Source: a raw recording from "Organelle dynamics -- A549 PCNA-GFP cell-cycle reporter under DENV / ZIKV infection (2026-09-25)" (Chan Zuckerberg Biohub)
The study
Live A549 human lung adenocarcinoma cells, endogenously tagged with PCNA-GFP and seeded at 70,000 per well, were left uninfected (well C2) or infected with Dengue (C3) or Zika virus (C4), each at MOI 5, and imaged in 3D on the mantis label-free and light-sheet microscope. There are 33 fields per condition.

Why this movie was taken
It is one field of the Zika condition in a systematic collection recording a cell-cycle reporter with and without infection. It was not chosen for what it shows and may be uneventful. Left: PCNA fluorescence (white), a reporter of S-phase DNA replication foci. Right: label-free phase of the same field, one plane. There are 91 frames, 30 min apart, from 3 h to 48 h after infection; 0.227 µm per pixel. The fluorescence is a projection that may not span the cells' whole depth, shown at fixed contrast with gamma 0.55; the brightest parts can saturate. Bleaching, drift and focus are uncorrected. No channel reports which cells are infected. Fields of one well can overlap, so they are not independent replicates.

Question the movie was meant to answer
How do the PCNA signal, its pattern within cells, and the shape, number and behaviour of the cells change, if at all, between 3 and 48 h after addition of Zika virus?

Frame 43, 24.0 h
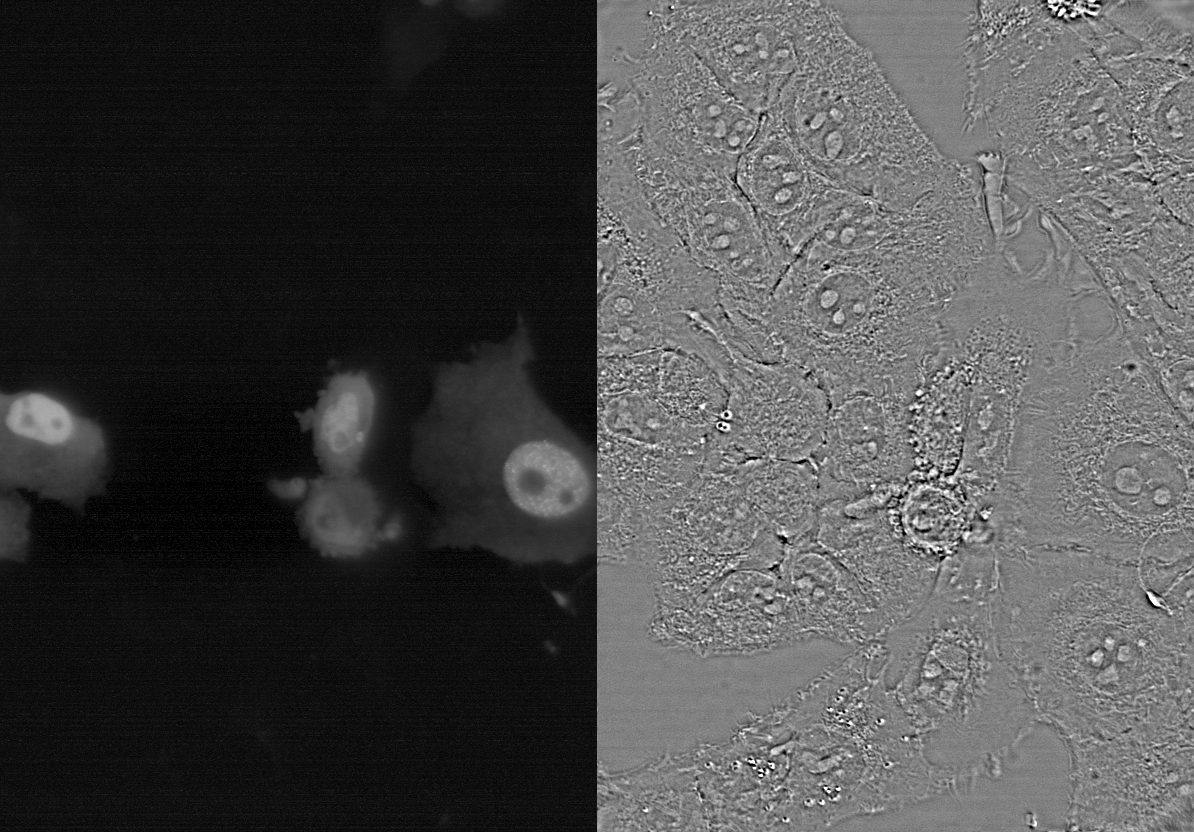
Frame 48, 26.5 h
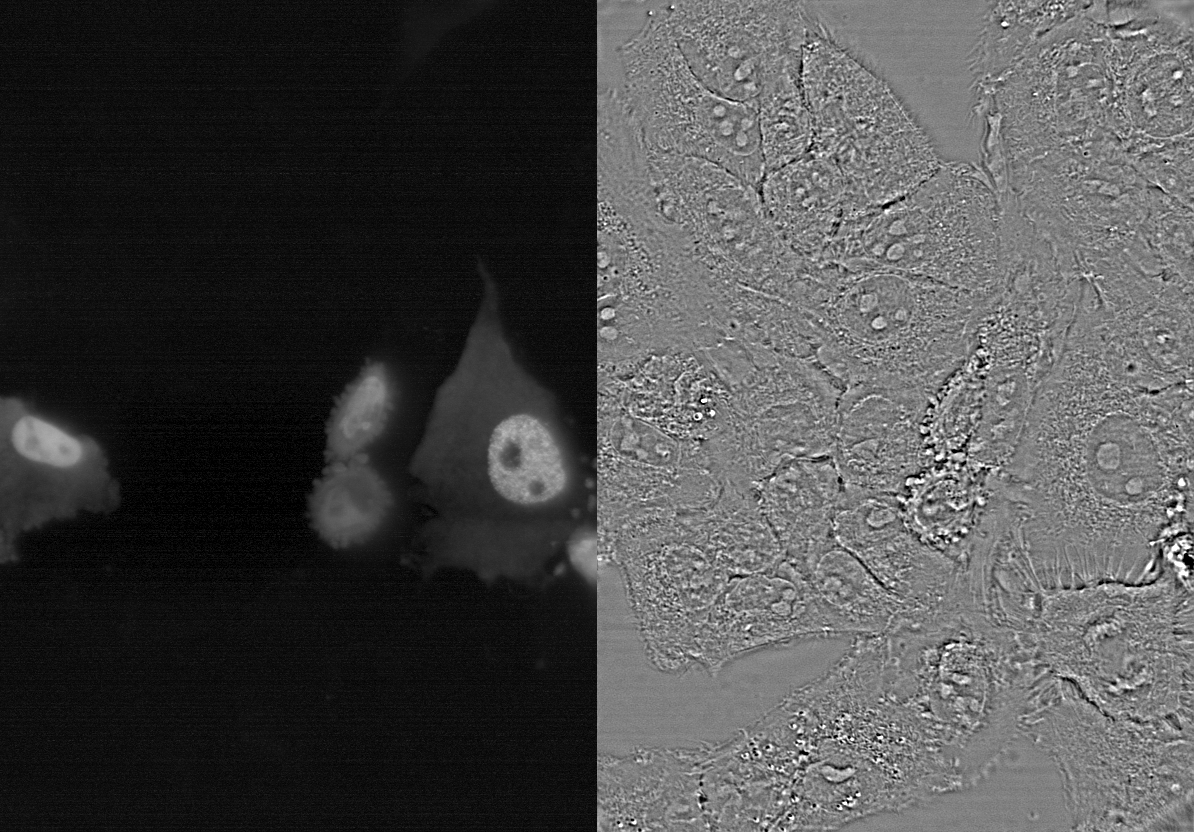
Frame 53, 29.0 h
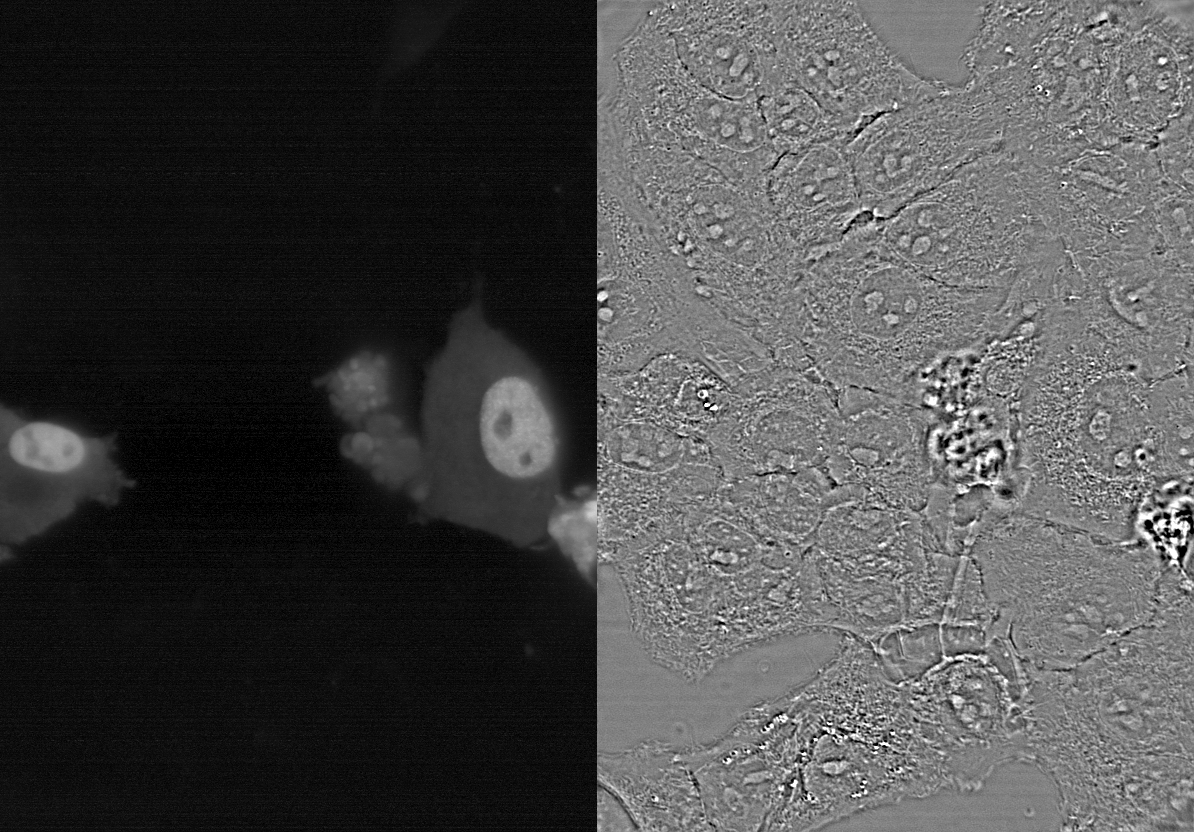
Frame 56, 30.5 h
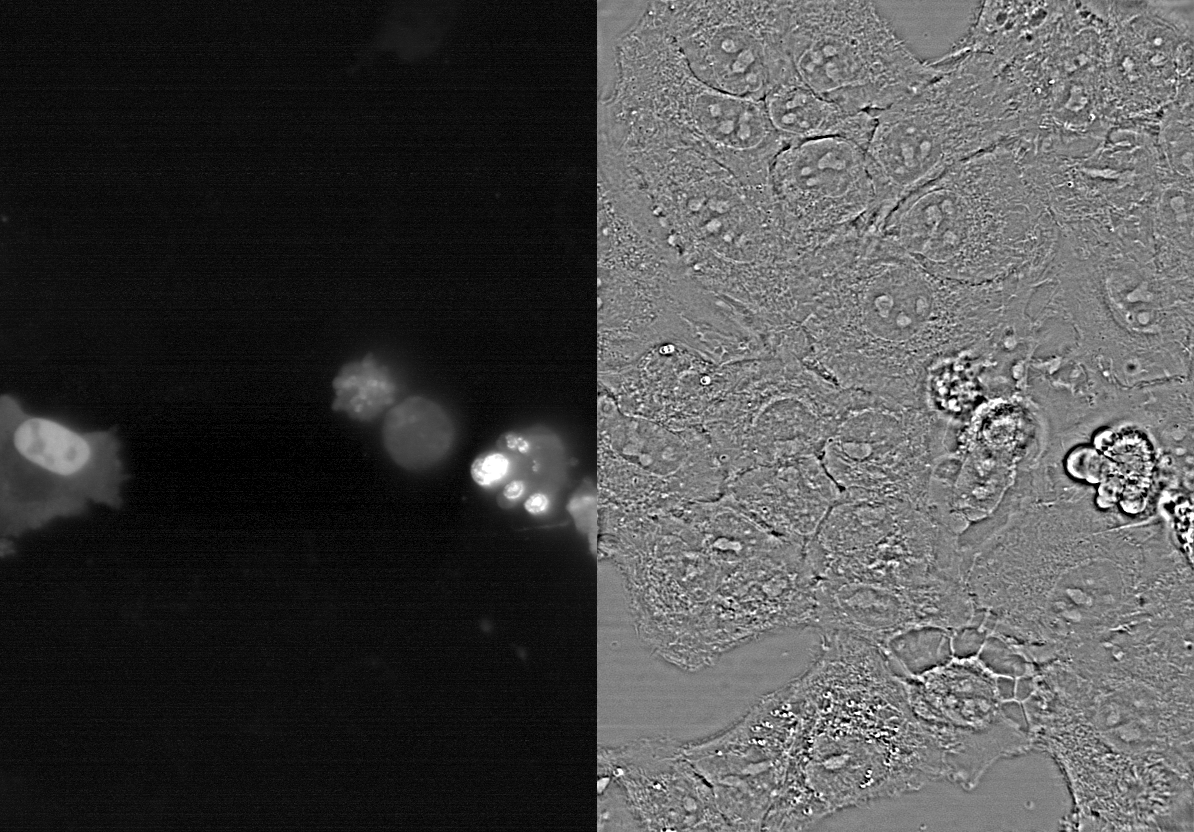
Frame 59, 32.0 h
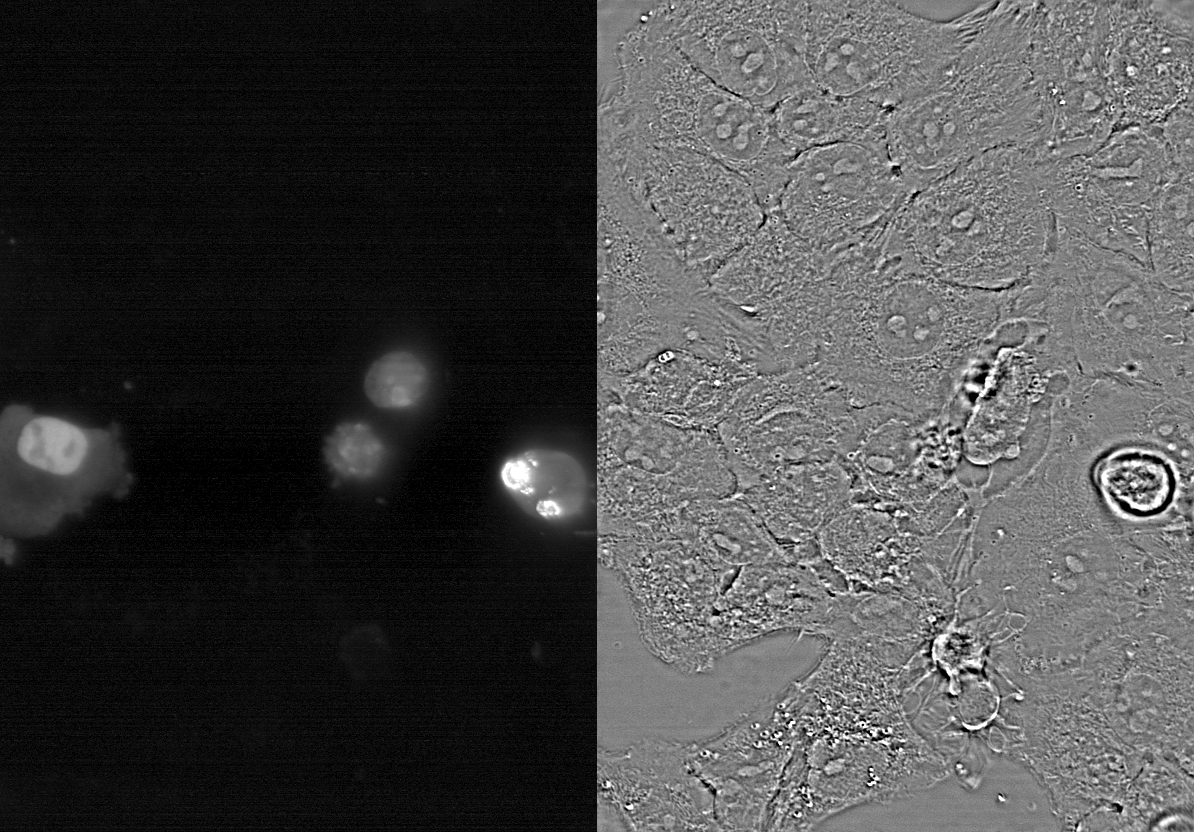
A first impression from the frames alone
S phase starts, fades after about 4 h without a mid- or late-S pattern, and the cell dies about 2 h later. PCNA foci appear at 24.0 h, persist as mottling to about 27.5 h, then become nearly even while the cell is still attached with an intact nucleus. The bright pair replicated visibly for at least 10.5 h and passed through rim and coarse-focus patterns, so normal completion is unlikely here. PCNA unloading may mark commitment to death hours before any shape change. Zika stress, DNA damage or nucleotide shortage are guesses.

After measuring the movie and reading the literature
DNA copying sites vanish before two cells die
In a well given Zika virus, 2 of 10 cells seen starting to copy their DNA lost the visible copying sites after about 3 hours and died about 2 hours later, which none of 18 uninfected cells did, but the numbers are too small to blame the virus.

What could not be tested comes first. Nothing in the movie says which cells are infected, whether DNA synthesis stopped, or whether caspases were active. There is one well per condition. Cause and commitment to death are inference.

A cell entering S phase gathers PCNA at sites of DNA synthesis. In uninfected cells the fine bright sites soften to a mottle, then build to rims and coarse spots. Contrast dips at about 2-5 h without vanishing, and S phase takes about 9-16 h where its end is seen.

The right-edge cell starts in the same way. Foci appear at 24.0-24.5 h and soften normally until 27.5 h. By 28.0 h contrast has dropped from 0.077 to 0.050, near its G1 value of 0.033, and it stays there. Total nuclear PCNA is unchanged; rim sharpness falls slightly but to the G1 level. The cell keeps its outline until 30.0 h and blebs at 30.5 h. So the first reader saw a real event, but it is a step, not a 4 h fade, and nucleoli become granular at 28.5 h, before collapse.

In C4_0253 a second cell loses foci about 3 h after entry and collapses about 2 h later, beside a neighbour whose foci stay sharp. That makes 2 of 10 followed entries in the Zika well against 0 of 18 in the uninfected well. By chance alone such a split is not rare (p about 0.12, assuming independence). By contrast relative to onset the two (0.31, 0.37) lie just outside the uninfected range (0.42-1.00).

The remaining entries limit the claim. Four reached coarse foci. Two in C4_0265 lost contrast at 9-10 h without a coarse stage and lived to the end; that duration overlaps the shortest uninfected S phase. One more looked even by eye, but its number did not confirm it. One contorted nucleus kept mottle until shortly before collapse. Focus loss therefore does not by itself decide death.

Projection: a plane selection that missed foci could in principle mimic loss, and raw planes were not available. A clear nucleolar edge, flat total and a focused neighbour in the repeat make this unlikely. The 30 min sampling hides the true speed, and the gamma inversion is approximate.

The nearest opened paper, PMC11765805, shows PCNA foci dissolving within minutes under hydroxyurea; what is left as new is the sequence leading to death in virus-exposed cells. Shutdown of the host cell and early apoptosis fit about equally. DNA breaks are less favoured, since Zika was reported not to cause them in A549. The record reports no results. Scoring every S entry in all fields, with EdU, caspase and viral markers, would decide.

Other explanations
1. Normal completion of S phase: 0.03 for the two rapid cells; 3-3.5 h with no coarse stage, versus about 9-16 h in uninfected entries that finished. Not excluded for the 9-10 h C4_0265 cells.
2. Defocus, bleaching, display: 0.04. Against: flat PCNA total in the main cell and a sharp neighbour in C4_0253. For: rim sharpness drops at both steps (0.108 to 0.099; 0.109 to 0.097) and C4_0253 integrated PCNA falls about 10% (1971 to 1783).
3. Normal mid-S dip: explains frames 44-50 but not values below 0.05.
4. Global host shutdown (translation, mRNA or energy): about 0.35. For: nucleoli turn granular 30 min after the step in the main cell. Against: no clear granularity in C4_0253 at frames 22-24. Not measured.
5. Early apoptosis stopping replication: about 0.35. For: 2 of 2 rapid cells died soon. Against: long survival in C4_0265. No caspase readout.
6. DNA damage or nucleotide shortage: about 0.15. Hydroxyurea removes PCNA foci with a half-time near 2 min; but Zika was reported not to induce double-strand breaks in A549 at 24 h.
7. Death unrelated to virus (sporadic, light, well effect): about 0.3. I did not systematically count deaths in the uninfected fields, and the 2 of 10 versus 0 of 18 difference could be chance.

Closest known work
Nearest, opened: PMC11765805. Same: live PCNA foci dissolve during S phase and PCNA joins the free pool. Differs: caused by hydroxyurea, no virus, and cells recover when it is removed. What is left as new is only the sequence in virus-exposed cells: focus loss, about 2 h of intact outline, then death, in 2 cells.
PMC9093132 (opened in passages): Zika causes DNA damage, unscheduled mitotic entry and mitotic catastrophe in neural progenitors; I saw no PCNA-focus timing.
PMC9606669 (opened in passages): Zika does not induce double-strand breaks in A549 at 24 h; replication foci not followed in the passages read.
Abstracts only: PMC5133962, Zika, p53 activation, arrest and apoptosis in progenitors; PMC5464964, endogenous PCNA tag as live cell-cycle reporter; PMC8177694, RNase L in dengue and influenza; PMC10653888, PKR stress response in dengue and Zika.
No paper found following PCNA foci to death in flavivirus-infected cells.

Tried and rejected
First submission claimed about 5 of 10 early stops; rechecked against a check and narrowed to 2 of 10 measured rapid cases. I also dropped the description of the C4_0265 losses as slow: two have step-like drops, only later. A whole-nucleus metric is affected by nucleolar edges and was repeated without nucleoli. Automatic S-entry calls included dying or contorted nuclei, discarded by eye. The first segmentation gave no output, replaced by a check. The tracker lost or swapped C4_0265 nuclei, so part of their fate rests on images. C4_0253 nucleolar masks are unreliable at frames 17-21. Searches on caspases and replication, NS5, and translation arrest gave no direct match. Not run: deaths in uninfected fields, dengue, raw planes.

